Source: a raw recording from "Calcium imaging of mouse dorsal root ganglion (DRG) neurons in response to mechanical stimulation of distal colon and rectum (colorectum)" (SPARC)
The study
The authors image calcium in mouse dorsal root ganglion (DRG) neurons while the attached distal colon and rectum is stimulated mechanically (distension, mucosal shear) and then chemically, to characterise colorectal afferents and locate them in thoracolumbar and lumbosacral ganglia.

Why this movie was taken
It is one of many recordings covering different ganglia, mice and stimuli, not chosen for what it shows. It films the S1 ganglion of mouse 20200320 (male, 22.8 weeks, zymosan group), live ex vivo and still connected to the colorectum. From the file name, the stimulus is mucosal shear (fluid flow along the lining); onset times are not recorded. VGLUT2 sensory neurons express GCaMP6f (brighter when calcium rises); only a small share of a ganglion's neurons serve the colon. Widefield. Top: fluorescence as deposited, reduced in size. Bottom: same field, aligned, each spot's rise over baseline relative to its surroundings (black none, white 4%), lightly smoothed. It hides field-wide changes; focus shifts, movement or debris can light it up, and rings or crescents during shifts are probably dust on the optics. 175 frames, 0 to 34.8 s, one in 12 kept, so brief events can be missed. Scale not recorded; the record's pixel size and frame rate don't fit this file.

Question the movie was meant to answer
Do any neurons in this ganglion change their calcium signal during colorectal mucosal shear, and if so, which and when?

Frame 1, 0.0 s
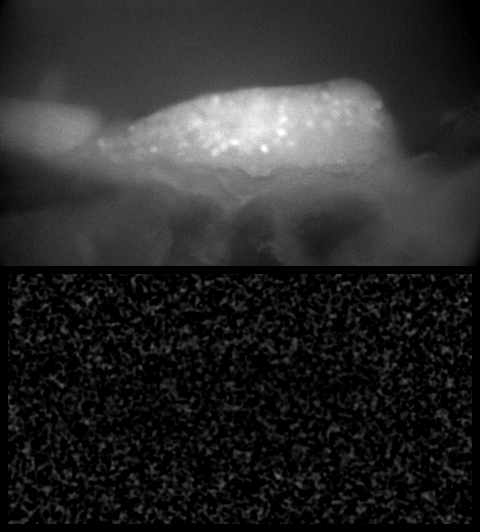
The S1 ganglion holds the cell bodies of sensory neurons, each with one axon branch running to the periphery and one to the spinal cord. Known anatomy has some S1 neurons reaching the distal colon and rectum through the pelvic nerve, while most serve other targets. When flow shears the mucosa, mechanically gated channels in suitable endings should depolarise them. Spikes then travel up the axon and can invade the soma, where voltage-gated calcium channels open and GCaMP6f brightens. A responder should therefore appear as a single soma-sized spot that rises quickly and decays over about a second, or stays raised if firing continues. Intracolonic zymosan is known to sensitise colorectal afferents, but one recording cannot show that effect.

At this moment the ganglion shows no detectable evoked activity. Dozens of round somata stand out against a diffuse glow, probably from deeper, out-of-focus neurons and axons, and the ganglion tapers at one end, probably toward a nerve or root. Bright somata need not be firing, because indicator level, resting calcium and depth also set brightness. The change map holds only fine grain, as strong outside the ganglion as within it, so no neuron has risen above baseline.

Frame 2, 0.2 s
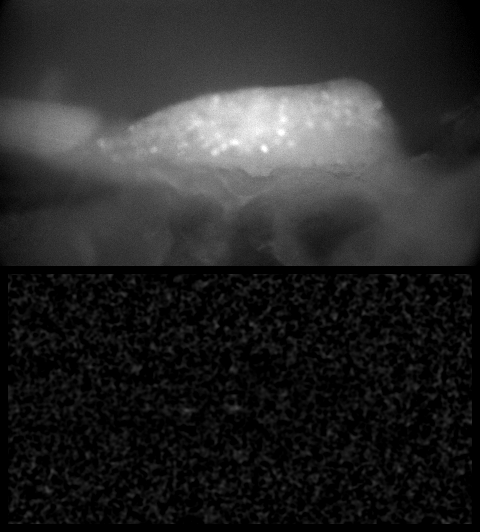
The ganglion still shows no convincing evoked activity. Two faint patches lie over the lower middle of the ganglion, but they barely exceed the surrounding grain and stay well below the 4% ceiling. They are flattened streaks rather than filled, soma-sized discs, and they appear together. In companion recordings of this ganglion, marks light up at the same two places on the image even at another focal depth, so dust on the optics explains them better than calcium entry. If two neurons were firing, GCaMP6f should brighten as filled discs over the next few frames.

The other somata keep their resting brightness. Either shear has not yet begun, or it is not driving enough spikes into these cell bodies to be detected; without a recorded onset time, this frame cannot separate the two.

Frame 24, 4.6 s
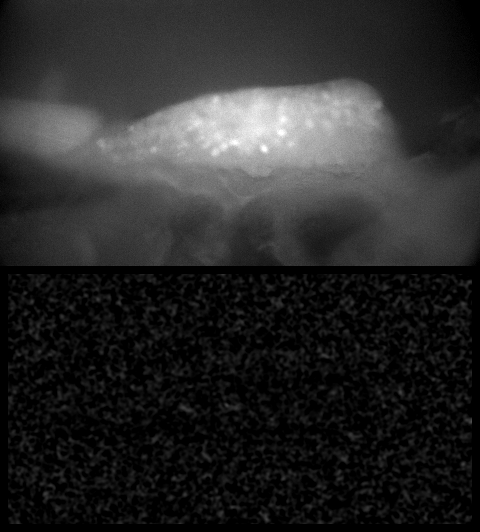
One neuron at the tapered end of the ganglion fires briefly, although no shear-related movement has yet appeared. A compact, filled spot beside the outermost bright somata jumps up at 2.8 s, by roughly 2% of local brightness within one 0.2 s step, and sinks back by about 3.6–3.8 s. The tissue is still throughout, so slip of a cell edge cannot produce such a step. The abrupt rise and sub-second fall are what GCaMP6f should report when a single spike or short burst opens somatic calcium channels. In an earlier mouse preparation of this kind, GCaMP6f resolved individual spikes in DRG somata (PMC6513768). This firing is probably spontaneous, although an unseen stimulus cannot be excluded.

The other somata remain at rest. The two lower-middle marks keep the same low level and look like thin arcs, which fits a fixed dust pattern better than calcium, since repeated firing should fill a cell body and add up.

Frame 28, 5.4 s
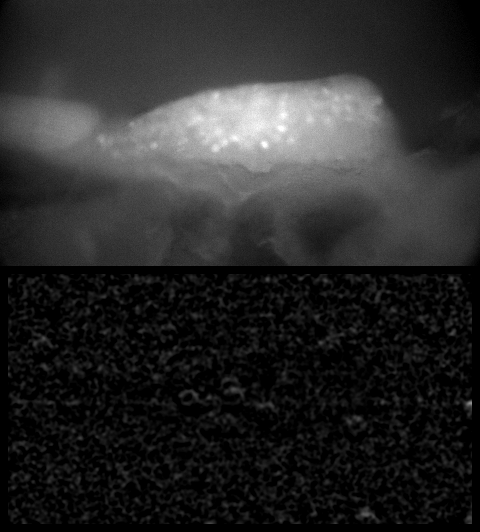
The S1 neurons show no calcium response at this moment, but the whole preparation has just moved. Up to 5.2 s the somata hold their positions. By 5.4 s the ganglion, the adjoining nerve- or root-like tissue and the underlying tissue have all shifted together in the same direction, by roughly a quarter of a bright soma's width, and the bright cells keep their arrangement. That is a passive tug or lift, since neuron cell bodies cannot move themselves.

The change map lights up at the same moment with hollow rings and arcs in the middle of the ganglion, plus patches outside it. Firing neurons should brighten as filled somata, so the rings are probably dust on the optics exposed by the shift.

The tug probably marks the start of flow in the attached colorectum, pulling through connected tissue. In companion shear recordings of this ganglion and of an L1 ganglion, pulsing movement begins at the same 5.4 s, and at this focal depth the first of four distension-like displacements does too. The timing is inferred and not recorded. If mucosal afferents are now being recruited, specific somata should brighten and stay raised once the tissue settles.

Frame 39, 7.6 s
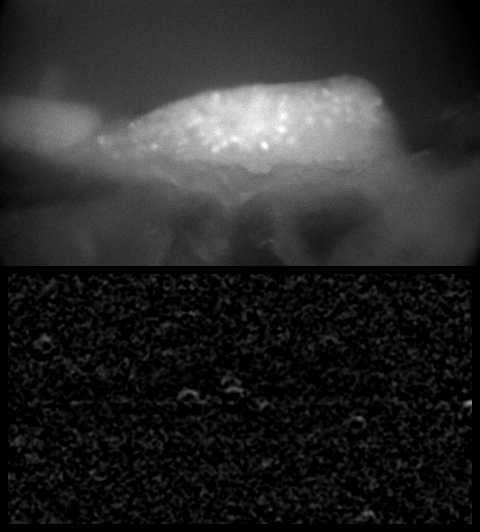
The S1 neurons stay quiet for two seconds after the tug, with no soma brightening as a filled disc or building a sustained calcium rise. The ganglion and neighbouring tissue remain near their new position, creeping back by only about a tenth to a seventh of the displacement, so the preparation is under a held load and was not briefly twitched. The arcs in the change map persist over the same spots, both on the ganglion and well outside it where there are no neurons, which strengthens the dust explanation.

If the tug marked the start of flow, conduction delay cannot explain the silence. Even slow C fibres, at roughly 0.5–1 m/s, should carry spikes over the few centimetres from colon to ganglion in about a tenth of a second. More likely, the visible somata include few shear-sensitive mucosal afferents, or these fire too sparsely to raise somatic calcium detectably. In an earlier survey, S1 held only about 8% of the lumbosacral colorectal afferents recorded, and about a fifth of those S1 cells were mucosal (PMC6513768). The displacement itself has evoked no visible firing either.

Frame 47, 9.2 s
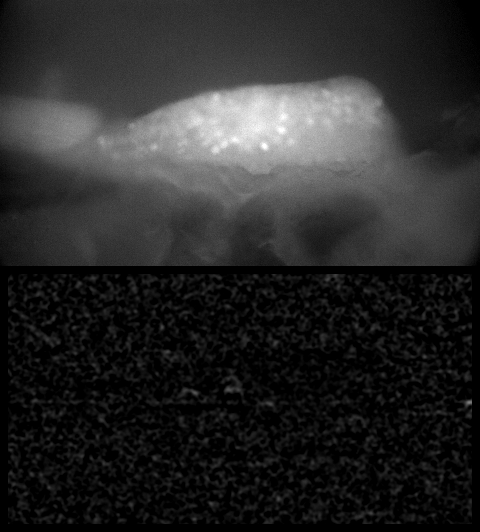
The S1 neurons still show no evoked calcium rise, while part of the pull on the preparation is suddenly released. The tissue creeps slowly toward its earlier position until 8.4 s, then jumps back by about half of the original displacement before 8.6 s, and by 9.2 s roughly a quarter of it remains. The arcs in the change map weaken with this return, both over the ganglion and well outside it. Somatic calcium decay would dim individual neurons and could not fade matching marks where there are no neurons, so a shrinking dust mismatch fits.

The slow part looks like viscoelastic creep, but the jump does not. A line or tissue attachment slipping free, or a change in flow or pressure, would fit; the movie does not report which.

No soma emerges as a filled disc as the arcs weaken, so they were probably not hiding a sustained response. Brief or sparse firing could still go undetected.

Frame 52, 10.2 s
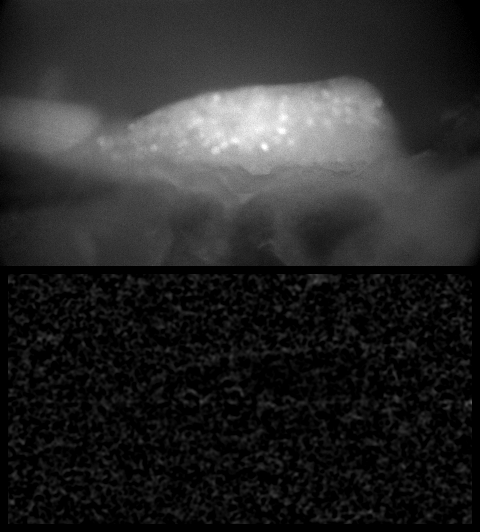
The neuron at the tapered end fires again at 9.4–9.6 s. Its spot returns at the same place beside the outermost somata as at 2.8 s, stepping up by about 2% of local brightness within 0.2 s and fading by about 10.2 s. The tissue moves by only a tiny fraction of a soma during this second, so edge slip is an unlikely cause. A second brief calcium transient from one soma suggests occasional single spikes or short bursts. Because this cell also fired before the tug, the firing is probably spontaneous and cannot be credited to shear.

A paired speck near the opposite margin at 9.4 s and another in the lower broad end at 9.8 s are isolated flickers at grain level. The remaining mid-ganglion arcs fade almost into the grain by 10.2 s and leave no raised soma behind, which further weakens the idea that they hid sustained firing.

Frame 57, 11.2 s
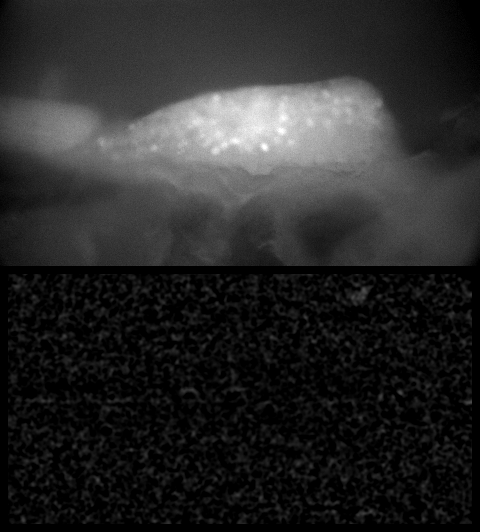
The S1 neurons stay at rest through this second: no soma brightens as a filled disc. The tapered-end neuron is quiet too, as expected of a cell that fires only every few seconds. The mid-ganglion arcs only flicker near the grain, so the tissue has essentially settled.

The clearest change lies in the bath beyond the ganglion's free margin, where there are no neurons. A faint, shape-changing patch enters there and drifts alongside the ganglion toward its broad end, probably debris carried by moving bath fluid. That movement says nothing about flow inside the colorectum.

A tiny speck at the broad end's margin at 11.0–11.2 s is too small and weak to count as a response. With motion now low, the silence more probably reflects few or no spikes reaching these somata than activity masked by the tug.

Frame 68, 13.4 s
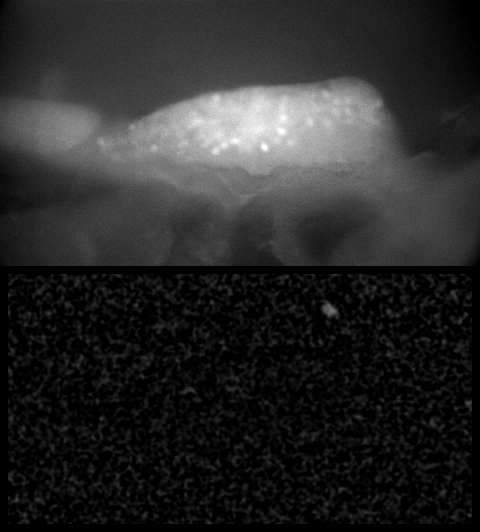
The tapered-end neuron fires twice in quick succession. Its compact, filled spot steps up at about 11.8 s, dips by 12.4 s, steps up higher at 12.6 s and has nearly faded by 13.4 s. The second transient starts before the first has cleared, so calcium from a fresh spike or burst adds to what remains. Each rise takes about 0.2 s and each fall well under a second, as GCaMP6f reports a few spikes followed by calcium extrusion and buffering. The tissue barely moves, and the bright soma next to it shows no matching step, so edge slip does not explain it.

This is the same place that lit up at 2.8 and 9.4 s. Since the cell fired before the tug, ongoing irregular firing explains it better than a shear response, although shear could still modulate its rate.

The other somata remain quiet. The brighter patch lies in the bath, wanders back and forth and nears the ganglion's margin, supporting suspended debris in moving fluid.

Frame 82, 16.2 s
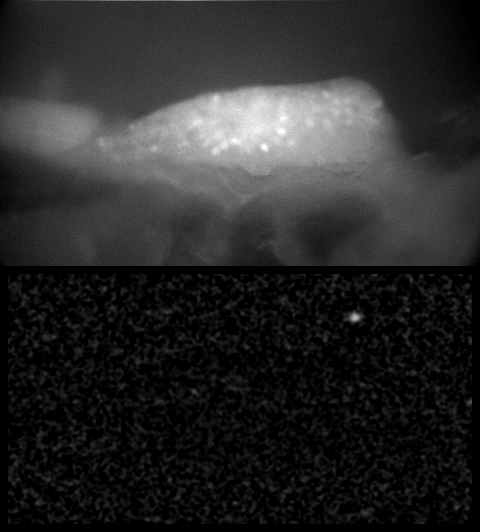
The S1 neurons return to silence: over nearly three seconds no soma brightens as a filled disc. The tapered-end neuron also stays quiet in the frames kept, so its double transient was not the start of sustained firing but another brief episode in an irregular pattern. Mucosal afferents under steady shear may adapt, yet this cell was already firing before the tug, so its pause need not reflect adaptation.

The only strong signal is not neuronal. It lies in the bath just beyond the margin of the broad end, sways back and forth along the ganglion while edging closer to it, and brightens unevenly as it becomes more compact. A soma cannot change place like this, so it is most likely a suspended particle in moving bath fluid, probably passing through best focus. If it passes over the ganglion, it could mimic a responding cell. The faint mid-ganglion arc only flickers, so the tissue remains mechanically settled.

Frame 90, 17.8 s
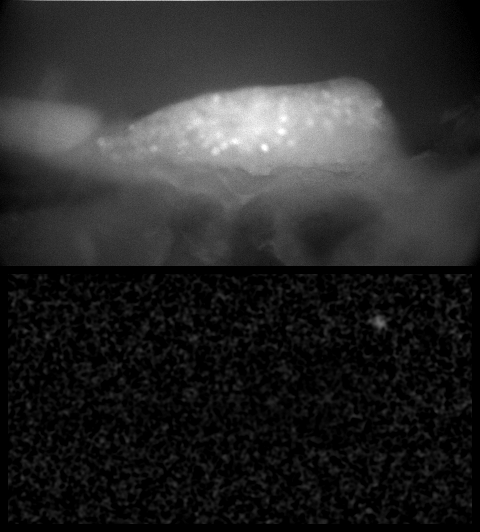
The tapered-end neuron fires another brief transient, peaking at 16.8–17.0 s and gone by about 17.4 s. It is weaker than the pair at 11.8 and 12.6 s in the change map, but it steps up at the same place and decays over the same sub-second course while the tissue is still, so it most likely reports another spike or short burst. The other visible somata keep their resting brightness and none rises as a filled disc.

The clearest signal still comes from the bath, which supports the suspended-particle reading. It slides along the margin toward the far corner of the broad end from 16.4 s while dimming and spreading, then stalls from about 17.2 s. Stop-and-go drift fits weak, uneven bath currents, and the dimming probably means it is leaving best focus. It has not crossed the ganglion, so it is not masking a neuron.

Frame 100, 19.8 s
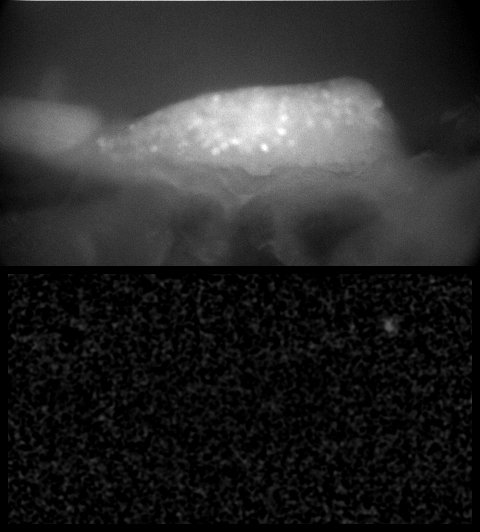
Most S1 neurons stay at rest for two more seconds, but the tapered-end neuron begins another faint transient as the interval closes. Its spot is near the limit of the change map at 19.8 s, yet the local brightness steps up by close to 2% with the tissue still. Taken with its earlier transients, this is probably another spike or short burst in an irregular, ongoing pattern.

More than half the recording has now passed without a sustained calcium rise. In an earlier survey with the same indicator, about a fifth of S1 colorectal afferents answered luminal flow and not distension, and the rest were muscular afferents that answered distension (PMC6513768). Few shear-sensitive cells among the visible somata would therefore be unsurprising, even if flow has been running since the tug.

The one clear signal is still in the bath. It creeps past the far corner of the broad end, changing outline and fading then partly recovering, as a suspended particle in weak flow would. It remains clear of the ganglion.

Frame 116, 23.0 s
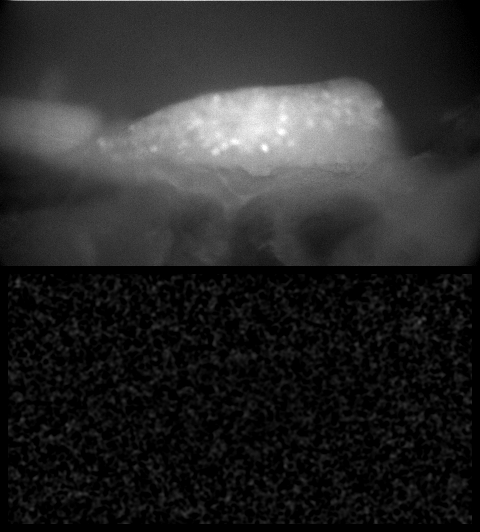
The tapered-end neuron fires again, stepping up at 21.8 s and fading by about 22.4 s, after the transient that began at 19.8 s dies away. The place, the fast rise and the sub-second decay match its earlier events, so one soma is firing a spike or short burst every few seconds.

A second site may be starting to change. From about 22.4 s the local signal in the lower middle of the ganglion drifts above its earlier level, though it stays within the visible grain, so it is not yet a convincing response. No other soma holds a calcium rise.

A very faint line follows the ganglion's free margin from about 20.8 to 22.4 s. That is probably slight residual movement of the tissue edge, since firing should light separate cell bodies and not a continuous border.

The bath signal spreads, weakens and nearly disappears by 23.0 s, as expected if a suspended particle is leaving focus.

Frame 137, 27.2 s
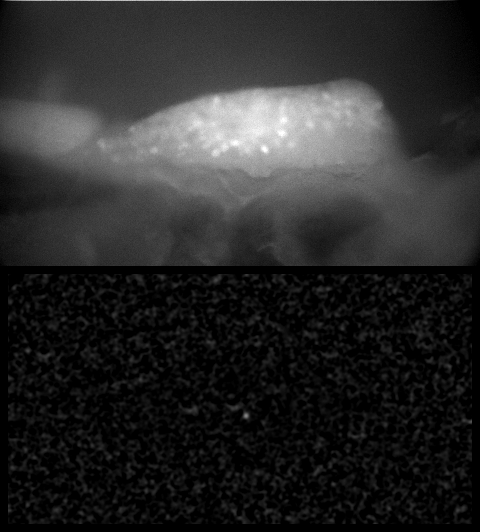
One neuron in the lower middle of the ganglion now shows the first calcium rise in this recording that builds and holds. It is barely above the grain at 23.2–23.8 s, visible by 24.4 s, clear by 25.0 s and still raised at 27.2 s, with local brightness up by about 2%. The signal is a compact, filled, roughly soma-sized spot that stays in one place between brighter somata, so it probably comes from a dimmer or deeper cell. A single burst would rise in a fraction of a second and fade within about one; a climb over some three seconds followed by a plateau suggests firing that gradually speeds up, with calcium entry then balancing clearance.

The steadiness argues against drifting debris. Thin crescents in mid-ganglion at 27.2 s mark a new tissue shift against dust, and the spot was established before them.

The tapered-end neuron meanwhile fires one more brief transient at 25.4 s, so the two cells behave quite differently. If flow began with the tug, the lower-middle cell responds some 17 s into it. Slow recruitment of a mucosal afferent would fit, but so would a spontaneous train.

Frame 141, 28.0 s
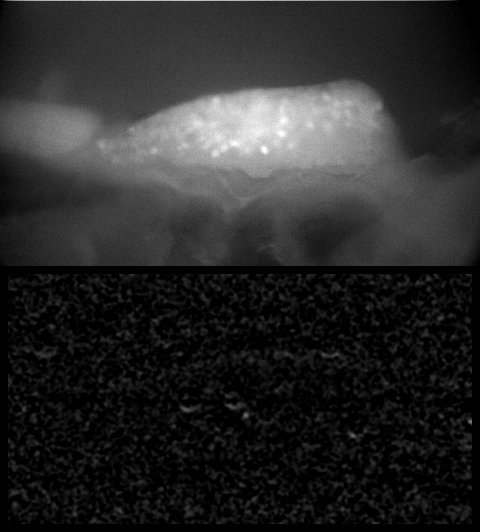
The lower-middle neuron's calcium starts to fall just as the tissue shifts again. Its filled spot stays beside the same bright somata, peaks at about 27.4 s and is dimmer by 28.0 s. Falling spike frequency would let calcium extrusion and buffering overtake entry. A small change in focus could also lower the signal, because the ganglion shifts by a small step between 27.0 and 27.4 s.

That step is passive: thin arcs strengthen together in mid-ganglion, along both margins of the broad end and beyond the tapered end, and none fills a soma, so they do not show newly recruited neurons. It may mark the end of flow. In a companion shear recording of this ganglion the pulsing movement that began at 5.4 s stops at 27.4 s, and in an L1 recording it stops about a second earlier. A calcium fall beginning then would suit a shear-driven afferent losing its stimulus, but the coincidence with movement keeps this a guess. The rise began well before the shift, so this movement did not trigger it.

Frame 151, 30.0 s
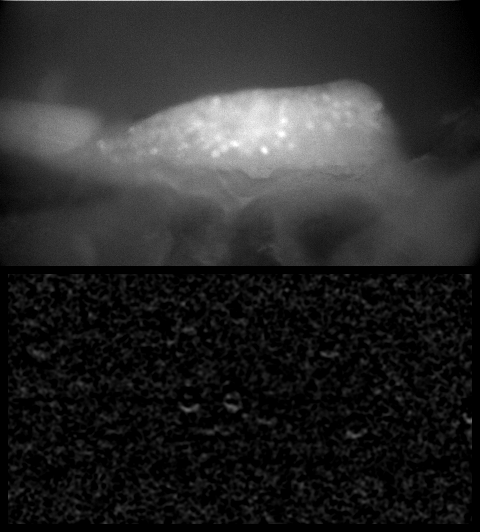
The lower-middle neuron's calcium rise now runs down. Its filled spot weakens unevenly after 28.0 s, remains just visible beside the bright somata at 29.4–29.6 s, and is almost in the grain by 30.0 s, some seven seconds after it first rose. Calcium clearance after an abrupt stop in firing should take about a second, so a fade over two seconds or more suggests spikes became sparser before ceasing. An afferent losing its stimulus or adapting, or the end of a spontaneous train, would fit.

The decline is less secure than the rise because the tissue is still being displaced. Hollow arcs sharpen in mid-ganglion, together with others on and beyond its margins, so a small focus change could have helped hide the neuron.

The tapered-end neuron fires another brief transient at 29.2–29.6 s, at its usual place. The slow drift of the tissue makes this one less certain than those seen while it was still, but it continues the same irregular pattern. No further soma fills with signal, so there is no sign of wider recruitment.

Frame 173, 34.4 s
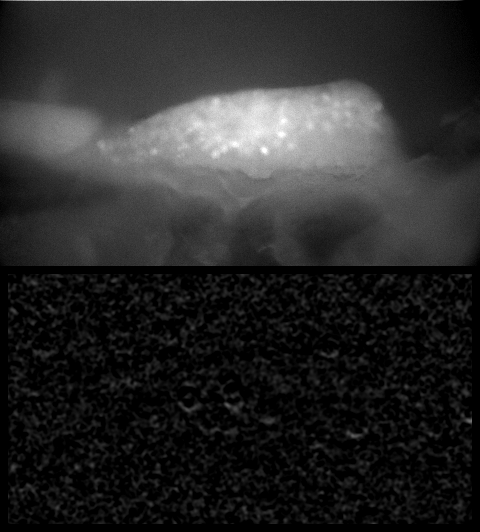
The tapered-end neuron fires once more, stepping up at 30.8–31.0 s and fading by about 31.4 s, at the place where it has flashed since the start of the movie. Its transients share a fast rise and a sub-second fall, so they almost certainly come from one soma firing single spikes or short bursts at irregular intervals. The firing is probably spontaneous, because it began before the first tug and has carried on after the second shift without an obvious change in rate.

The lower-middle neuron's last traces sink into the grain by about 30.6 s and it does not brighten again, so its rise remains one episode of seven to eight seconds.

The hollow arcs persist with little change through 34.4 s, so the tissue is holding its displaced position, and this shift brings no visible recruitment.

Two neurons are therefore active, one briefly and repeatedly and one in a single sustained episode, while the rest stay silent. That fits sparse colorectal innervation, but only the sustained episode is a plausible candidate for a shear response.

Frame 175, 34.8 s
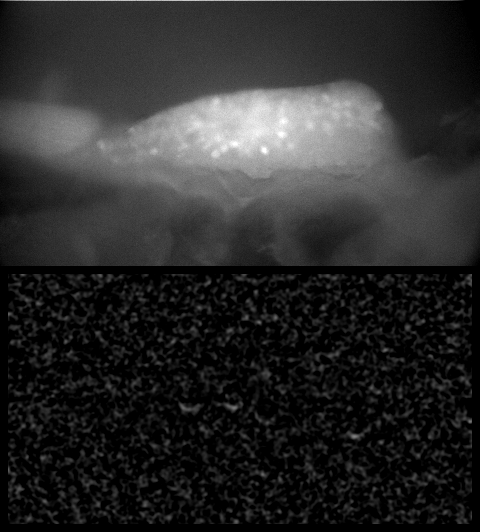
The S1 neurons end the recording without detectable evoked activity: no soma fills with signal in the last 0.4 s, and neither the lower-middle nor the tapered-end neuron brightens. The grain strengthens at 34.8 s, but equally over bath and ganglion, so it is noise and not a broad calcium rise. The mid-ganglion arcs still mark the held tissue shift against dust.

Across the movie, two neurons were active. The tapered-end cell gave about ten brief transients, from 2.8 to 31.0 s, before, between and after the tissue shifts, so it was most likely firing spontaneously. The lower-middle cell gave one sustained rise, building from about 22.5 s, clear from 25 to 27 s and gone by about 30.5 s. If the shifts at 5.4 and 27.2 s mark the start and end of flow, it became active late in flow and its calcium fell as flow stopped. That would suit a mucosal afferent, though a single episode could equally be spontaneous. Silence in the other somata fits sparse colorectal innervation, although weak spiking or deeper cells would escape detection. Repeated, time-stamped shear evoking the same neuron would be needed to settle it.

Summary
S1 sensory neurons carry signals from peripheral tissues, including the colorectum, to the spinal cord. Mucosal shear should open mechanically gated channels in suitable endings. Spikes reaching the soma then admit calcium, and GCaMP6f brightens. Most visible neurons stayed at rest throughout, but two were active. A soma at the tapered end gave about ten brief transients, near 2.8, 9.4, 11.8, 12.6, 16.8, 19.8, 21.8, 25.4, 29.2 and 30.8 s, each rising by roughly 2% of local brightness within 0.2 s and fading in under a second. A neuron in the lower middle showed one sustained rise that built from about 22.5 s, was clear at 25–27 s and was gone by about 30.5 s, which suggests continued firing that grew and then became sparser. A tug displaced the whole ganglion between 5.2 and 5.4 s. About half of it was released abruptly at 8.4–8.6 s, and most of the rest crept back. A small shift the other way came at 27.0–27.4 s and held. The strong signal at 13–20 s lay in the bath and drifted, so it was probably a particle.

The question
The movie answers this partly. Two neurons changed their calcium signal. The tapered-end soma did so repeatedly, but it fired before the first tug, between the two shifts and after the second, so its activity is probably spontaneous and not evoked. The lower-middle neuron is the only candidate shear response: faint from about 22.5 s, visible by 24.4 s, near its plateau at 25–27 s, falling from about 27.4 s. Its rise is more secure than its fall, because the tissue moved during the fall. Onset is not recorded, but companion shear recordings of this ganglion and of an L1 ganglion move in pulses from 5.4 s until 27.4 and 26.4 s. The shifts here at 5.4 and 27.2 s therefore probably mark flow starting and stopping. On that timing, the lower-middle neuron became active about 17 s into flow and declined as flow ended. A single episode cannot prove that shear caused it. No other visible soma responded convincingly, although sparse firing, brief events between kept frames or deep cells could be missed.

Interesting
1. The sustained rise was slow and late, and came from a soma that did not stand out at rest. An afferent recruited gradually by prolonged flow would fit. In an earlier survey about a fifth of S1 colorectal afferents were mucosal cells that answered flow and not distension (PMC6513768). No comparable rise appeared at this place in a distension recording at the same focal depth, though large movements there could hide one. I am fairly sure of the rise but unsure of its cause. Repeated timed shear, retrograde tracing from the colorectum and a calcium-independent reference fluorophore would test it.

2. The tissue movements may serve as a stimulus clock. At this focal depth, a distension recording shows four displacements of about five seconds, the first starting at 5.4 s, like the stepped protocol published for such preparations (PMC6513768). Spontaneous gut contraction is less likely as the cause if the bath contained nifedipine, as in that earlier work. The movements are certain and their link to the stimulus is probable; the partial release at 8.4–8.6 s is unexplained. A recorded pump or pressure signal would settle it.

3. The tapered-end soma looks like an ongoing irregular firer. A spot at the same place also flashes in three companion recordings of this ganglion, two with distension and one with shear. Zymosan sensitisation, dissection injury or normal background firing could all cause this, and one animal cannot choose between them. I am confident of the transients and unsure of their origin. Longer no-stimulus baselines in zymosan and saline mice would test the first idea. Blocking conduction in the nerve to the colorectum would show whether the spikes start in the gut or near the soma.

